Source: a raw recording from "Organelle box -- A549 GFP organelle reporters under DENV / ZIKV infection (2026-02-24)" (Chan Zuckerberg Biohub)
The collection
Live A549 human lung adenocarcinoma cells, each well carrying one GFP-tagged organelle marker (MAP4, TOMM70, VPS35, ATG101, RAB11A or PEX3), were imaged in 3D every 6 h on a spinning-disk confocal, in two uninfected wells, one Dengue-virus well and one Zika-virus well, so that organelles can be compared across conditions.

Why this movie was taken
It is one of nine fields from Zika well D4 with the ATG101 marker; nobody chose it for what it shows. Left panel: GFP-ATG101, a marker for autophagosome formation sites, as a maximum projection that may not span the full cell depth, shown with gamma 0.7 and fixed contrast; the brightest parts can saturate. Right panel: label-free phase of the same field, one plane. Scale 0.352 µm per pixel. Four frames: 0, 6, 12 and 18 h after the first, which was a few hours after virus addition; dose not given. No channel reports which cells are infected. Cells may move, divide or detach unseen between frames. Bleaching, drift and focus are uncorrected. Fields of one well may overlap and are not independent replicates.

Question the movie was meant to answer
Do the distribution and brightness of GFP-ATG101, and the cells' shape and number, change over 18 h in a Zika-exposed well, and if so how, compared with uninfected and Dengue wells?

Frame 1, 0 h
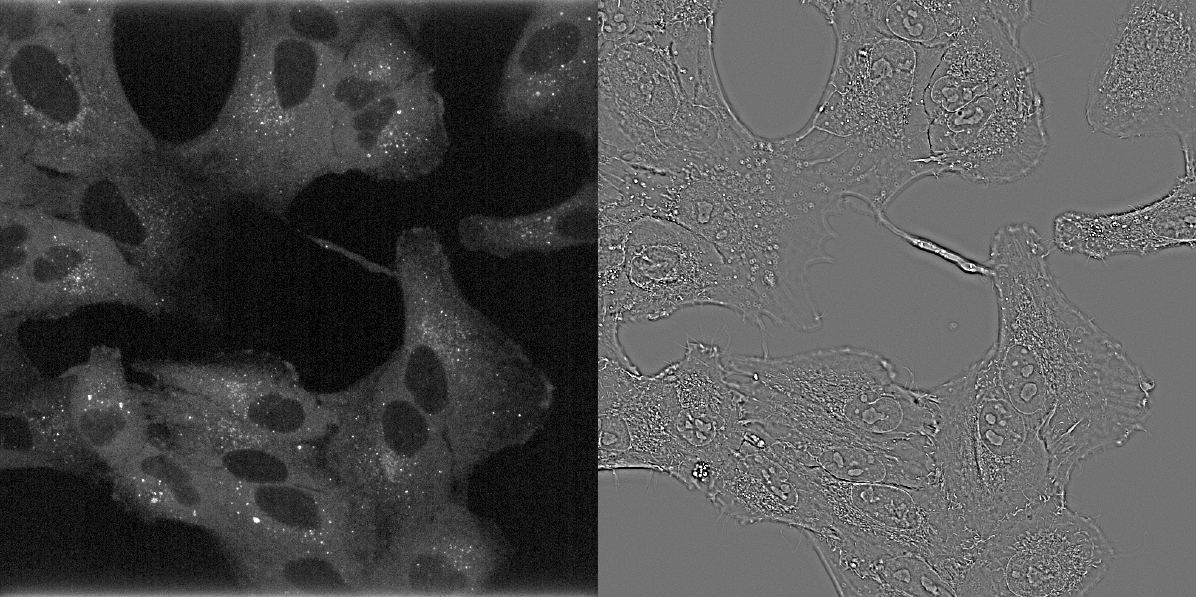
GFP-ATG101 reports on the ULK1 complex, in which ATG101 pairs with ATG13 and works with FIP200 and the kinase ULK1 to start autophagosomes. From other work, active mTORC1 restrains this complex in fed cells; when the restraint lifts, cytosolic complexes gather at ER-associated sites, appear as puncta and disperse as the autophagosome matures. Zika virus remodels ER membrane into replication compartments, and its NS4A and NS4B proteins have been reported to suppress Akt-mTOR signalling and induce autophagy in other cells. The experiment asks whether exposure shifts ATG101 between cytosol and puncta, and whether cells change shape or die.

At this first time point, the A549 cells look healthy: flat, well-spread islands with ruffled or thin lamellar edges, clear nucleoli and open space to migrate into. Most ATG101 is diffuse in the cytosol and weaker in the nuclei. Nearly every cell also has small puncta, often clustered beside the nucleus, consistent with basal initiation, though some brighter spots could be aggregates or lysosomal GFP. Puncta number varies between neighbours, and one upper cell has a lobed or multiple nucleus. A thin cytoplasmic process containing ATG101 reaches across a gap between islands, probably a trailing tether. Nothing here identifies infected cells, so this is an early post-exposure reference, not an uninfected baseline.

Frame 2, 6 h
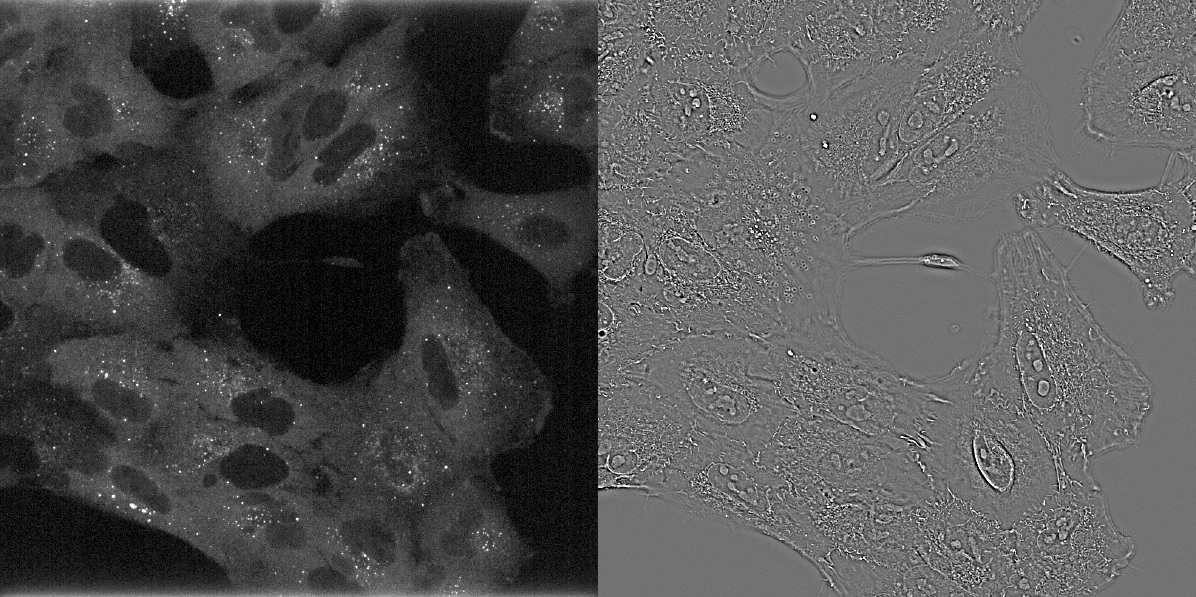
The A549 cells are spreading and migrating into open space, with no visible collapse of the layer. The upper and lower islands have met on the left through advancing lamellae. Separately, cells around the hole within the upper island have moved in, so it shrinks from more than 1,400 µm² to a small round opening of about 300 µm². Such closure needs Rac- and Arp2/3-driven actin protrusion and new adhesions, so these cells' motility is intact; migration, spreading and division could all contribute to the crowding, and six-hour gaps cannot separate them.

The intercellular process still spans the central gap, but its thick segment has shortened from about 28 to 12 µm with little gain in width, leaving a spindle-shaped swelling between thin threads that reach the cells on both sides. Cytoplasm has probably drained from most of its length. That favours a tether being thinned and withdrawn as the cells part, though it has not visibly let go.

ATG101 remains mostly cytosolic, with perinuclear puncta that vary between cells. The pale cell beside the central gap still has a single large nucleus and dim ATG101, probably reflecting lower reporter expression or thinness. Six hours far exceeds the minutes-long life of typical initiation sites, so similar puncta suggest continuing turnover or stable aggregates, without a clear Zika-linked shift.

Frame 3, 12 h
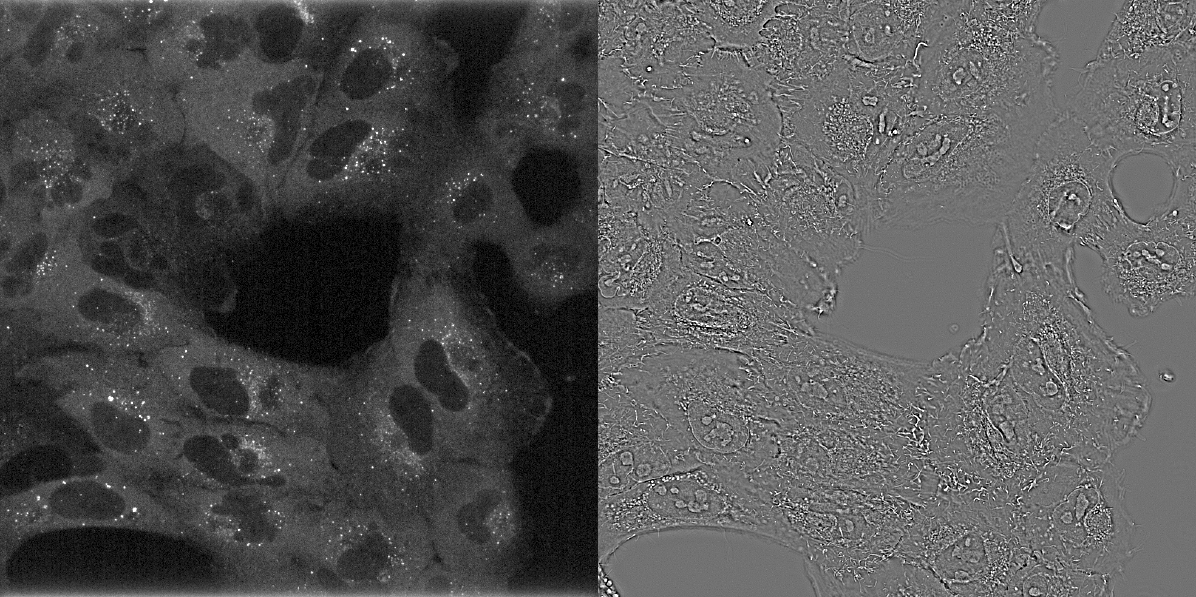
The A549 cells keep closing their sheet: the upper hole has sealed, and cells on the right now bridge the two islands around a small new opening. The central gap is thereby enclosed but not clearly smaller. The intercellular process is gone, either reabsorbed or detached. Protrusion and adhesion therefore still work, with no obvious widespread death.

ATG101 remains largely cytosolic, but in several cells the fine puncta now crowd around a rounded, ATG101-poorer area beside the nucleus, and some of these nuclei are indented or lobed. In other work, Zika gathers ER into a ring-shaped compartment around the centrosome, next to a bean-shaped nucleus, in 23% of infected astrocytoma cells at 12 h and 79% at 24 h (PMC8699624). These areas could be early examples, but a normal centrosome-Golgi region lies in the same place and no infection marker settles it. In two lower-island cells, if correctly matched, the cluster now lies on the opposite side of the nucleus, probably through nuclear repositioning during migration.

The pale territory by the gap, which held one nucleus, now holds two groups of ATG101-poor rounded bodies, as though two pale cells lie there, from division or immigration. Several of these bodies contain nucleolus-like structures, so many are probably nuclear lobes rather than vacuoles. The small separate bodies beside some other nuclei could be micronuclei. Coarse bright spots persist in the lower-left cells, so the response remains patchy.

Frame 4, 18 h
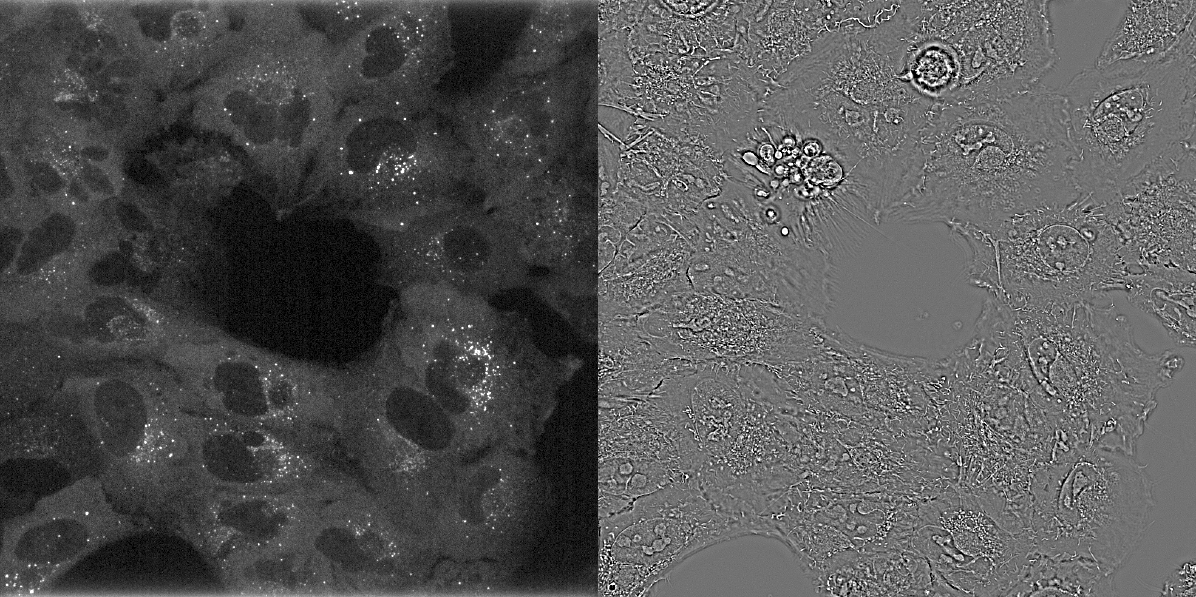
At least one cell is now probably dying. At the upper-left edge of the central gap, one of the two pale cells has contracted into a cluster of refractile blebs with retraction fibres still anchored toward the gap. This suggests apoptosis, in which caspase-activated ROCK1 typically drives actomyosin blebbing. Its remnants keep dim ATG101 with a few puncta, while the pale cell below it stays spread with a lobed nucleus. Zika, light stress or background death could all be the cause; unmodified A549 cells were largely protected from Zika-induced death over several days in one study (PMC7349056). A second cell, about 17 µm across, has rounded up on top of the sheet with no ATG101 visible in it, so it may be detaching or dying above the projection; mitosis is not excluded.

The other cells keep migrating, and the small right opening has sealed. The central gap has stopped closing: it keeps about the same area and now extends toward the dying cell, whose retraction opened that corner.

In the cell to the right of the gap, the signal in ATG101 puncta has risen about threefold since 12 h, and coarse puncta ring a rounded, ATG101-poorer and granular area that presses into the nucleus. The cell above the gap shows a smaller rise, its puncta filling a deep nuclear indentation. More initiation, slower turnover or aggregation would fit. The ring and concave nucleus resemble the Zika replication compartment, but Golgi and centrosome also occupy this site, and uninfected cells show indented nuclei with puncta in the hollow. Most neighbours change little, so infection of these two cells remains a guess.

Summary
ATG101 belongs to the ULK1 complex, which starts autophagosomes. It is diffuse in the cytosol until complexes gather at ER-associated sites as puncta. From 0 to 18 h most GFP-ATG101 stays cytosolic, with small, often juxtanuclear puncta that vary between neighbours. By 12 h, puncta in several cells crowd around a rounded, ATG101-poorer area beside the nucleus. By 18 h one cell to the right of the central gap has about three times its 12 h punctum signal and a second rises less, while most neighbours change little. Snapshots 6 h apart cannot separate faster initiation from slower turnover or aggregation.

The A549 cells remain motile. Islands meet by 6 h, the upper hole seals by 12 h and a small right-hand opening seals by 18 h, but the central gap does not shrink from 12 to 18 h. An intercellular process shortens to a spindle on thin threads at 6 h and is gone by 12 h. More nuclei occupy the field at the end, from division, immigration or both. At 18 h one cell is blebbing and probably dying, and another has rounded up above the sheet.

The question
Partly. Within this field, cytosolic brightness changes little (median about 5% lower at 18 h). The area covered by cells rises from about 53% to 80%, and most cells stay flat and spread. Total punctum signal per cell area is roughly steady, or up 30% if only brighter spots are counted; that rise is carried by the two cells beside the gap.

Compared with other fields, crowding is not specific to Zika: coverage also rises to 78–84% in three uninfected fields and 73% in one Dengue field, and cytosolic brightness falls by a similar few to 12%. Punctum signal per cell area falls by 40–51% in the three uninfected fields and 31% in the Dengue field, but holds steady here and in a second Zika field. Exposed cells may therefore keep ATG101 puncta that uninfected cells lose as they crowd. This is weak evidence: the Zika fields started lower, the Dengue field ended at a similar level, the Zika and Dengue fields come from one well each, and focus is uncorrected. Infected cells are not identified. Puncta per cell across all fields, with wells as replicates, would be needed.

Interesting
1. In several cells at 12–18 h, puncta ring a rounded, ATG101-poorer area beside an indented nucleus; at 18 h some are visibly granular. Zika builds a ring-shaped ER compartment beside bean-shaped nuclei in astrocytoma cells within 12–24 h (PMC8699624), so timing and shape fit. A second Zika field shows similar rings. However, lobed or indented nuclei with puncta in the hollow are common in uninfected fields too, so nuclear shape alone is not a sign of infection. Confidence is low to moderate. Stain for NS3 or dsRNA, Golgi and lamin, and score the ringed areas blind against mock.

2. Many other ATG101-poor bodies, as in the pale cells, are probably nuclear lobes, because several contain nucleolus-like structures; small separate ones could be micronuclei. Uninfected fields show similar bodies, so they are unlikely to be a Zika effect or an early sign of death. A DNA dye would settle this.

3. Strong puncta arise in isolated cells. This could reflect uneven infection, reporter expression or cell-cycle state. The heterogeneity is clear, its cause unknown. Image every few minutes, then stain the same cells for viral envelope, WIPI2 and LC3, with and without bafilomycin.

